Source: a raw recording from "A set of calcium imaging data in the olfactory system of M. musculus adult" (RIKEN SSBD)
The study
A collection of in vivo two-photon GCaMP recordings at several levels of the adult mouse olfactory system, made to compare activity during nasal airflow (natural breathing, artificial sniffing or continuous flow) and during odors at several dilutions.

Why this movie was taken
It is one trial of a series with different odors and airflow modes, not chosen for what it shows. It images mitral/tufted cells in the olfactory bulb of a living mouse, inferred to be their dendrites in glomeruli; GCaMP variant not recorded. From the file labels, the odor is acetophenone 1:100 under continuous airflow in place of sniff pulses; the odor itself may be pulsed. No stimulus or breathing trace exists; odor onset near 54 s is only inferred from sampled trials of the series. Both panels show the same 509 x 24 µm strip. Top: fluorescence, fixed contrast, lightly smoothed. Bottom: dF/F against the mean of 47-52 s, 4 µm blur: black no change, red +30%, yellow +80%, white +150% or more, blue -25%, cyan -50%. Frames are 0.106 s apart, each the mean of 3 scans, covering 47.0-68.8 s of a 76 s recording. Motion and bleaching are not corrected, so tissue shifts can mimic signal changes.

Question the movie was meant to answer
Does fluorescence in this strip change around the presumed odor period under continuous airflow, and if so where, when and in which direction?

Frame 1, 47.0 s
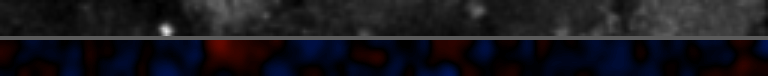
Mitral and tufted cells, the output neurons of the olfactory bulb, carry the GCaMP calcium reporter here. Each typically sends one apical dendrite into a single glomerulus, where its tuft receives glutamate from sensory axons that share one odorant receptor. Depolarization opens calcium channels, so a brighter tuft reports excitation. Periglomerular and granule interneurons push back with GABA, so calcium can also fall below its resting level. Sensory neurons are known to respond to airflow pressure as well as to odorants, and sniffing normally delivers both in pulses. Continuous flow removes that rhythm, and the trial asks which dendrites acetophenone then excites or suppresses.

The strip probably crosses a few glomeruli: two hazy brighter areas, one near the compact bright spot and a broader one at the far end, look like dense dendritic neuropil, with dimmer tissue between them. The compact spot could be a cell body or a dendrite cut end-on.

About 7 s before the presumed odor, the dendrites appear to be near rest. Small rises and dips are scattered along the strip, mostly well under 30%, as expected from noise and spontaneous activity. The strongest rise sits over the hazy area near the bright spot, possibly ongoing or airflow-driven activity in one glomerulus, though a single frame cannot separate this from tissue movement.

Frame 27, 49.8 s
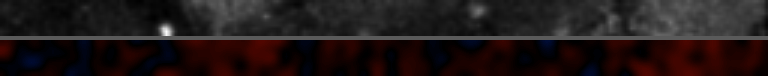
The dendrites remain around their resting calcium level, with no sustained excitation or suppression before the presumed odor. Brief, local rises come and go. The dim tissue short of the far hazy area brightens at 47.4 s by roughly 10-25% and is back to baseline or just below by 48.0 s. A weaker rise, of about 10%, then appears beyond the first hazy area at 48.4 s and has gone by 48.8 s.

The first patch spans some 80 µm, about the size of a mouse glomerulus, so it could be a spontaneous burst shared by tufts there. Its fast loss and the extra structure that briefly appears within it also fit tissue shifting through the focal plane.

By 49.8 s both hazy areas are mildly brighter together, by about 5%, within the range of the strip-wide dips seen at 48.0 and 48.8 s. Common input or brain movement could cause this. The earlier rise near the bright spot did not last, so it was not steady airflow-driven activity.

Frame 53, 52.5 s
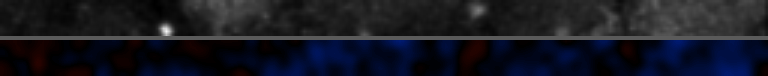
The mitral/tufted dendrites are still fluctuating around rest, and no part of the strip holds a rise or fall that could be called a response. The two hazy areas, which brightened together at 49.8 s, part at 50.2 s: the far one dips while the one near the bright spot stays slightly up. At 51.6 s the far area rises alone, mildly, then fades by 52.1 s, as dim tissue between the two areas brightens by roughly 10%, and by up to 20% in places.

That middle patch is about 50 µm wide, ends sharply beside a small bright spot, and is gone by 52.5 s. Such separate, glomerulus-sized flickers would fit brief spontaneous bursts shared by tufts of one glomerulus, and a strip-wide cause explains them less well. Local tissue movement remains possible.

The weak dimming of the middle and far areas at 52.5 s, about 5%, resembles the dip at 50.2 s, so it is not evidence of inhibition.

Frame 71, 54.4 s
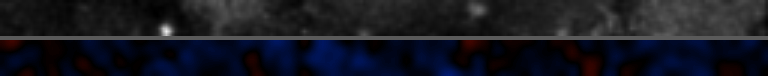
The mitral/tufted dendrites show no odor response up to 54.4 s, just past the presumed onset. What they do show is a short, shared rise before it. The dim tissue between the two hazy areas brightens slightly at 53.1 s while the far area dips. By 53.5 s both hazy areas and most of the tissue between them are up, by about 5% on average and under 15% anywhere. The area near the bright spot is back at or below rest by 53.8 s, and the far one by 54.1 s.

Glomeruli receiving different receptor inputs would not be expected to rise together unless they shared a drive, such as airflow pressure or centrifugal input. The rise is only about twice the usual frame-to-frame fluctuation, so a brief shift in focus is at least as likely. This weakens my earlier preference for glomerulus-specific bursts.

The mild dimming at 54.1-54.4 s matches earlier dips, so it does not show inhibition. Odor may not yet have reached the epithelium, or its sensory drive may still be too weak to register.

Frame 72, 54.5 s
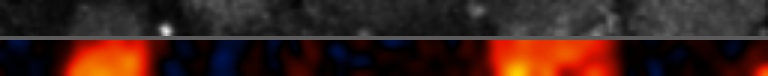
Acetophenone has probably just reached the sensory epithelium, and mitral/tufted tufts in at least two separate glomeruli are strongly excited. Within one 0.1 s step, calcium climbs from baseline to roughly 30-55% above it, more in small spots, in two patches: one about 55 µm wide, beyond the bright spot on the side away from its hazy area, and one about 85 µm wide, just short of the far hazy area. The second fills the same stretch of tissue that flickered at 47.4 s. A small rise at the strip's far end may belong to a third glomerulus.

Tissue between the patches and both hazy areas stay near rest. The sharp borders, and compact spots that hold their positions, argue against movement. This pattern fits synchronous glutamate release from sensory axons whose receptors bind acetophenone. A pressure change at odor switching could also trigger it.

The dim tissue I treated as lying between glomeruli evidently contains glomeruli itself, with low resting fluorescence. No inhibition is evident in neighbours yet.

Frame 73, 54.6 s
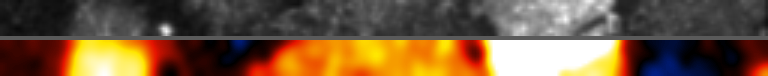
Acetophenone drive is still building, and mitral/tufted tufts between the two early patches have now joined them. This stretch, roughly 140 µm wide, was at rest one frame ago and now sits about 50-80% above it, as high as the early patches were at their start. Its width suggests one large glomerulus or two adjacent ones.

Meanwhile the first patch passes 100%, and the one short of the far hazy area passes 150% over most of its width, beyond the map's range. The lag of about 0.1 s probably reflects weaker or less sensitive sensory input that needs more odorant to fire the tufts, though a later arrival at its part of the epithelium would also fit.

A thin quiet gap separates the new patch from the strongest, consistent with separate dendritic compartments. The far hazy area shows slight dimming beside the strongest glomerulus, within earlier noise, so lateral inhibition is not yet shown.

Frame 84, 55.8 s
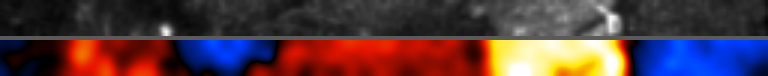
Excitation of the mitral/tufted tufts has already broken into surges, with weaker glomeruli losing their response faster. The first surge fills the wide middle patch to 150% by 54.8 s, after the first patch has peaked near 110%. The strongest glomerulus dips at 55.1 s, refills beyond 150% at 55.2 s, dips again at 55.7 s and is climbing once more at 55.8 s, a spacing of about 0.6 s. The first and middle patches mark the second surge only as a pause near 50-65%, then fall to about 25%. Adaptation and feedback inhibition may shorten their responses. A compact process or cell body at the strong glomerulus's edge loses half its signal at 55.1 s and then becomes the brightest structure.

Suppression is now credible. The far hazy area dims from about 54.9 s and reaches 20-25% below rest, outlasting the earlier dips. The hazy area near the bright spot first rises by about 20% at 54.8 s, then swings either side of rest. The roughly 0.4-0.5 s lag fits GABA from interneurons recruited by the excited glomeruli, but in other recordings suppressed mitral/tufted calcium usually came with reduced glutamate input (PMC8059884), so lost sensory or airflow drive is an equal candidate.

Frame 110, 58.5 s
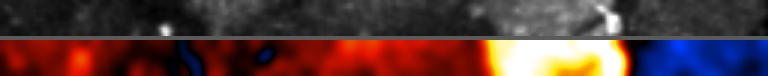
Acetophenone-driven excitation continues as regular surges rather than a plateau. The strongest glomerulus peaks near or above 150% at about 56.0, 56.5, 57.1, 57.8 and 58.4 s, and between surges its tuft empties to roughly 60-100%. The first and middle patches follow each of the first four beats, but their peaks shrink, from about 50% to 15% and from 55% to 20%. Tissue beyond the first patch also rises by 10-15% each time. The compact process stays brightest throughout, so it probably holds calcium longer.

No rhythm of this period was present before odor, so breathing alone is a poor explanation. The 0.6 s spacing equals the interval of the series' artificial sniffs, and companion odor trials surge at nearly the same moments, so odor is probably delivered in timed pulses. The shrinking peaks in the weaker glomeruli then fit adaptation of sensory axons or growing inhibition.

The far hazy area stays below rest but moves with the beat, from about 15% below at surges to 23% below between them. The hazy area near the bright spot swings from slightly above rest to about 10-15% below, in step with the excited tufts. Shared input or focus shifts explain that better than lateral inhibition from them.

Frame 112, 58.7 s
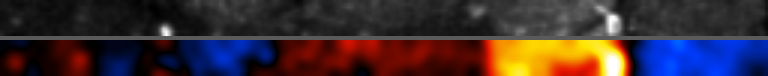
The mitral/tufted tufts are ending another surge: calcium falls across nearly the whole strip within about 0.2 s. The strongest glomerulus drops from around 150% to roughly 55-75% over most of its tuft, the middle patch from about 20% to 12%, and most of the first patch slips to or just below rest, leaving only its outer edge raised. The compact process or cell body at the strong glomerulus's edge stays brightest, again the slowest to lose calcium.

The hazy area near the bright spot swings from slightly above rest to about 12% below, while the far one deepens from about 14% to 22% below. Both swings coincide with the excited tufts losing calcium, so they fit a shared pause in sensory drive, as between odor pulses, better than inhibition that grows with their activity. Delayed GABA release after the surge remains possible. Bright structures hold their positions, arguing against sideways movement, but a small shift in depth could add to so fast and widespread a fall.

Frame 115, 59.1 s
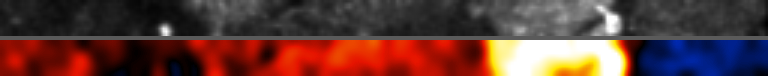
Acetophenone-driven excitation surges again, and the strongest glomerulus leads. Its tufts refill with calcium from roughly 70% to above 150% between 58.7 and 59.0 s, while the middle patch stays below 15% and the hazy area near the bright spot stays below rest. Only at 59.1 s do the others follow: the middle patch reaches about 30%, the outer edge of the first patch about 25%, and that hazy area swings to almost 20% above rest. Most of the first patch barely passes rest, so its response is fading.

This lead of 0.1-0.2 s, with structures holding position, is hard to explain by a focus shift alone. It fits a glomerulus whose sensory axons are most sensitive to acetophenone. This peak comes about 0.6 s after the last, keeping the beat, which suits regularly pulsed odor better than a wandering breathing rhythm.

The far hazy area recovers to about 10% below rest around its neighbour's peak. Immediate lateral inhibition would predict the opposite, so slow inhibition with a shared rise added, or altered tonic drive, now seems likelier.

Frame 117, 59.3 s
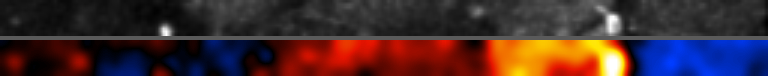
The surge in the mitral/tufted tufts is collapsing, again across the whole strip and within about 0.2 s. The strongest glomerulus falls from above 150% to roughly 45-70%, while the compact process or cell body at its edge stays brightest. The hazy area near the bright spot is already nearing rest at 59.2 s, when the middle patch is still at its peak of about 30%. By 59.3 s the middle patch is down to about 18%, most of the first patch is at rest, and that hazy area is slightly below it.

The far hazy area deepens from roughly 10% to 19% below rest while its excited neighbour loses calcium. It therefore rises and falls with the others around a lowered level, which supports a shared rhythmic drive, probably the odor pulses, over a slower suppression from inhibition or lost tonic input. Delayed GABA release could still contribute. The unequal falls argue against a uniform brightness change, though a small depth shift could add to them.

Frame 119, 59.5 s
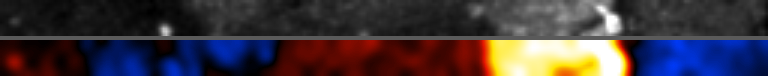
The strongest glomerulus starts another surge on its own, while the other mitral/tufted tufts stay at the bottom of their cycle. Its tuft holds near 60% above rest at 59.4 s, then jumps to roughly 100-145% over most of its width by 59.5 s. The middle patch meanwhile has slipped from about 18% to 10% and stays there, most of the first patch sinks to nearly 10% below rest, and the hazy area near the bright spot sits about 8% below.

This repeats the lead seen before 59.1 s, again keeping the 0.6 s beat. That supports a regular drive, probably pulsed odor, which reaches threshold first in the sensory axons best tuned to acetophenone. A steep rise in one tuft beside flat or falling neighbours argues against a depth shift as the main cause. The first patch is now dipping below baseline between surges while odor drive continues elsewhere.

The hazy area near the bright spot was already dimming at 59.4 s, so this jump did not cause it. The far one stays about 16-18% below rest without deepening, so fast lateral inhibition from its neighbour still lacks support.

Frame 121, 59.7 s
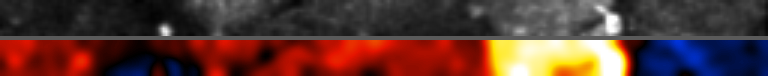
The surge spreads from the strongest glomerulus to the other mitral/tufted tufts, repeating the order seen before 59.1 s. The strongest tuft peaks close to 150% at 59.6 s, when the middle patch is still near 12%. By 59.7 s the middle patch reaches roughly 20%, while the leader is already slipping slightly. The first patch responds mainly at its outer edge, about 25% up, and most of it barely rises above rest. About 0.6 s separates this surge from the last, so timed odor pulses acting on glomeruli with different acetophenone sensitivity remain the simplest explanation. Spread through bulb circuits is also possible.

The hazy area near the bright spot climbs from about 8% below rest to 15% above it, though tissue around the spot stays low. An oblique dark streak sharpens beside this area, so a small focus shift may add to its rise.

The far hazy area eases to about 10% below rest just after its neighbour peaks, again the opposite of fast lateral inhibition and consistent with a rhythm riding on a slower suppression.

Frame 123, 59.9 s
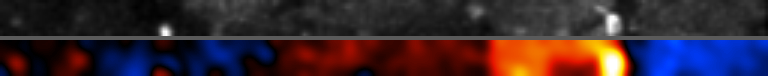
The surge in the mitral/tufted tufts is ending, as the shared drive withdraws and calcium is cleared over about 0.2 s. The order resembles that before 59.3 s. The first patch and the hazy area near the bright spot are already close to rest at 59.8 s, while the middle patch still holds near 18%. By 59.9 s the middle patch is about 10% above rest and that hazy area roughly 6% below. The strongest tuft falls steadily to about 45%, its lowest trough so far, from a peak about 0.6 s after the last one, adding another cycle to the rhythm.

A dark wedge within that tuft, beside the compact process, falls to about 20%. It is probably a poorly labelled pocket, such as an unlabelled cell or vessel, rather than less excited dendrites. The process itself again stays brightest.

The far hazy area deepens in two steps to about 20% below rest as its neighbour declines. This again fits lost rhythmic drive, though delayed GABA or a slight depth shift could contribute.

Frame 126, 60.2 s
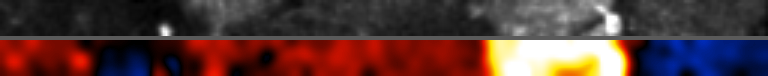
Another surge of excitation builds in the mitral/tufted tufts, about 0.6 s after the last, so the rhythm continues. The strongest glomerulus again leads by a wide margin: its tuft climbs from about 45% to roughly 85% above rest at 60.0 s, nears 150% at 60.1 s and holds there at 60.2 s. The middle patch starts up almost with it, but only from about 10% to 18%. The hazy area near the bright spot turns clearly positive only at 60.2 s, and in the first patch only the outer edge does; most of that tuft, 8% below rest at 60.1 s, merely returns to baseline. A common drive, probably pulsed odor, meeting unequal acetophenone sensitivity still explains this order best, with the first patch now largely unresponsive.

The dark wedge brightens with the surrounding tuft but less, which fits a poorly labelled pocket receiving some out-of-focus light.

The far hazy area eases from about 20% to 10% below rest while its neighbour rises. This again opposes fast lateral inhibition, though inhibition delayed by a few tenths of a second could still produce the troughs.

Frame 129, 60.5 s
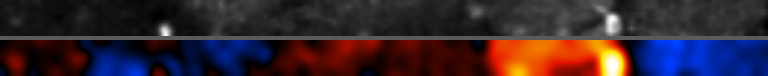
The surge is ending in the mitral/tufted tufts, and their peaks are staggered as well as their onsets. The strongest glomerulus begins to lose calcium at 60.3 s, just as the middle patch reaches its peak of roughly 25%. By 60.4 s the hazy area near the bright spot is back near rest and most of the first patch is below it, while the middle patch holds near 18%. By 60.5 s the strongest tuft is at about 30-55%, the middle patch near 8%, that hazy area about 6% below rest and most of the first patch about 10% below. The compact process again stays brightest.

The middle patch's peak reaches 30-40% in a stretch about 45 µm wide with a slanted edge, so the patch may hold two glomeruli, or unequally driven dendrites within one.

The far hazy area holds at about 10% below rest at 60.3 s, then deepens to 16-18% as its neighbour declines. Withdrawal of a shared rhythmic drive still fits best, though GABA delayed by 0.2-0.3 s would look similar.

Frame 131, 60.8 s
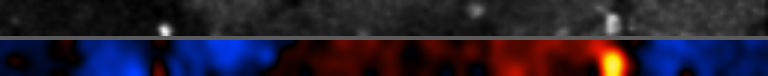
The mitral/tufted tufts have missed a surge: at the established interval of 0.6 s the strongest glomerulus should have been rising again by about 60.7 s, but it keeps losing calcium. Its tuft falls from about 45% above rest to roughly 25% and then to about 15% at 60.8 s, well below its earlier troughs. The compact process at its edge drops from above 150% to around 70-100%, so even this slow compartment is now emptying. Sensory drive has probably lapsed. Ten surges have filled about six seconds since onset, which would suit a timed odor period ending; a pause in the rhythm is the alternative, and the next few tenths of a second should help separate these.

The first patch is now clearly low, about 15% below rest over most of its tuft, continuing a decline that began between surges while odor was still driving its neighbours. The middle patch stays only about 5% up, and the hazy area near the bright spot deepens to roughly 14% below rest.

The far hazy area instead eases, to about 10% below rest, while its neighbour is still falling. That departs from their earlier shared rise and fall and would suit waning inhibition, but the change is small.

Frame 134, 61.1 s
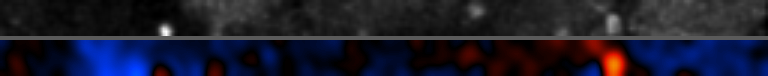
Acetophenone-driven excitation is still switching off in the mitral/tufted tufts, with no new surge about 0.9 s after the last peak. Odor offset now looks likelier than one skipped beat, though a longer pause remains possible. The strongest tuft drifts from about 15% to within 5% of rest, and the middle patch returns to about baseline. The compact process falls smoothly to roughly 30-50%, as expected of calcium clearance without fresh input.

The first patch, excited earlier, settles at about 15-20% below rest. Because it was already dipping below baseline between the last surges, this is not simply an offset response. It could reflect lingering feedback inhibition, afterhyperpolarization or depressed sensory input.

The hazy area near the bright spot recovers to about 5% below rest, and the far one eases to about 8% below, while the excited tufts decline. This opposite movement would suit waning inhibition, but a streak sharpens again in the first area, so a depth shift may contribute.

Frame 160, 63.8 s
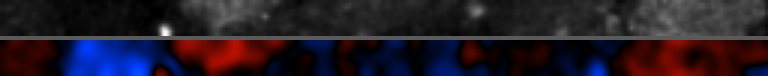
Acetophenone drive has probably ended, and the mitral/tufted tufts settle into an after-response that differs between glomeruli. The strongest glomerulus and the middle patch sit near rest or slightly below, with no surge for over 3 s, so odor offset is now much likelier than a skipped beat. The compact process empties to about 12% by 62.0 s and reaches rest by about 62.9 s.

The areas dimmed during odor now overshoot. The far hazy area reaches rest by 61.5 s and rises to roughly 15% above it by 63.4 s; the one near the bright spot follows more unevenly, reaching about 12% at 63.8 s. This fits release from slow inhibition with rebound, or returning tonic drive. A speckle and sharper texture in the nearer area mean a lasting depth shift could contribute.

The first patch stays about 20% below rest within fixed borders, too long for a simple afterhyperpolarization. Detector offset still counted in the baseline means the true loss is larger. A second acetophenone trial repeats this loss, while guaiacol, which excites the same patch less, leaves none. Persistent inhibition or reduced glutamate input is likelier; suppressed mitral/tufted calcium elsewhere usually came with less glutamate (PMC8059884).

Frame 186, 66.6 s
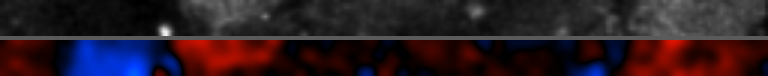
The mitral/tufted tufts hold their after-response rather than returning to rest, about 6 s after the last surge. The first patch stays roughly 20% below baseline within the same borders, about 60 µm apart, which match the tuft that acetophenone excited. That match makes a glomerulus-specific cause likely, such as lasting inhibition or depressed release from its sensory axons. Both hazy areas stay roughly 10-15% above baseline on average; the far one brightens to nearly 20% at 66.2 s, but not lastingly.

The strongest glomerulus and the middle patch only drift within about 10% of rest, dipping together at 65.2-65.6 s and recovering by 66.6 s. With no rhythmic surge, odor drive appears to be over.

A raised level this steady makes my earlier idea of rebound less likely, since rebound firing should fade. Raised tonic drive or a depth shift fits better: the bright spot keeps a paired rise and fall at its edges, a sign that tissue has moved since baseline, by under 1 µm sideways. So small a shift could not by itself darken the whole first patch.

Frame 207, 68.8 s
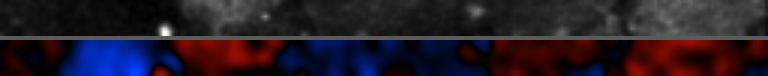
The mitral/tufted tufts hold their glomerulus-specific after-response to the end of the recording shown, about 8 s after the last surge, with no renewed odor drive. The first patch stays roughly 20% below baseline within the same borders, and both hazy areas stay about 10-15% above it. Neither is returning to rest. Bleaching alone could not raise some areas while lowering others, so lasting changes in synaptic drive or inhibition, a small depth shift, or a mix of these remain the candidates.

The middle patch slips slightly below rest by 68.1 s, reaches roughly 10% above at 68.4 s, and is below again at 68.8 s. The flicker largely respects that patch's borders, while the strongest glomerulus barely changes and the far hazy area fades slightly. It is like the flickers before odor, so probably spontaneous activity or noise in dim tissue rather than a response. The strongest glomerulus remains within about 10% of rest, so even its large excitation left no lasting calcium rise.

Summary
Mitral/tufted tufts collect input from receptor-specific sensory axons within glomeruli, while GABAergic interneurons restrain them; GCaMP reports the resulting calcium. From 47.0 to 54.4 s the tufts only flickered around rest. At 54.5 s two separate patches rose abruptly, and a wide middle patch joined at 54.6 s. The strongest glomerulus exceeded 150%. By 55.8 s the first and middle patches had fallen to about 25%, and the far hazy area was 20-25% below rest.

Excitation was rhythmic from the start. The strongest glomerulus surged ten times between 54.7 and 60.2 s, about every 0.6 s (1.65 Hz), with weaker glomeruli usually following by about 0.1 s and fading faster. This fits timed odor pulses meeting unequal acetophenone sensitivity. No surge came after 60.2 s, and calcium drained by about 61-63 s, probably after odor offset.

The first patch sank below rest between surges from about 58.7 s. Afterwards the strongest glomerulus returned near rest, the first patch stayed about 20% low, and both hazy areas stayed 10-15% high through 68.8 s.

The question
Yes, fluorescence changes, in both directions. Increases begin at 54.5 s in the first patch and the strongest glomerulus; at 54.6 s they include the middle patch, reaching roughly 50% to above 150%. Surges continue until about 60.2 s and decline by 60.5 s. The far hazy area stays about 10-23% below rest during the response, deepest between surges, while the one near the bright spot swings either side of rest. After the response both rise and the first patch stays low (68.8 s).

The movie answers where, when and in which direction clearly for excitation, and partly for suppression and after-effects, which movement could distort. The pattern repeats in a second acetophenone trial, and guaiacol gives a different one from the same onset, so it depends on the odor. Strict attribution still lacks a recorded stimulus and a blank trial.

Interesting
1. Surges repeat every 0.6 s despite continuous airflow, but only during odor. The interval equals the series' artificial sniff, companion odor trials surge at nearly the same times, and only the periodic-airflow trial examined shows the beat before odor. Pulsed odor is therefore likelier than breathing or an internal bulb rhythm. I am confident of the rhythm and fairly confident of its external timing. Record respiration and odor concentration, and vary the pulse interval.

2. The far hazy area drops during odor yet eases with its excited neighbour's surges. This could mean slow inhibition, or lost tonic drive, with a shared rhythm on top; in other work suppressed mitral/tufted calcium usually came with reduced glutamate (PMC8059884). Confidence is good for the dimming, low for the mechanism. Image glutamate alongside calcium and block GABA receptors locally.

3. The first patch falls below rest during the late odor and stays low for 8 s within the borders of its own response, while the more strongly excited glomerulus does not. The second acetophenone trial repeats this; guaiacol trials do not. Depressed sensory input or lasting inhibition could explain it. Confidence is good for the loss, low for the cause, because tissue also moved slightly in both acetophenone trials. Repeat with a calcium-insensitive reference fluorophore, blank trials and several dilutions.

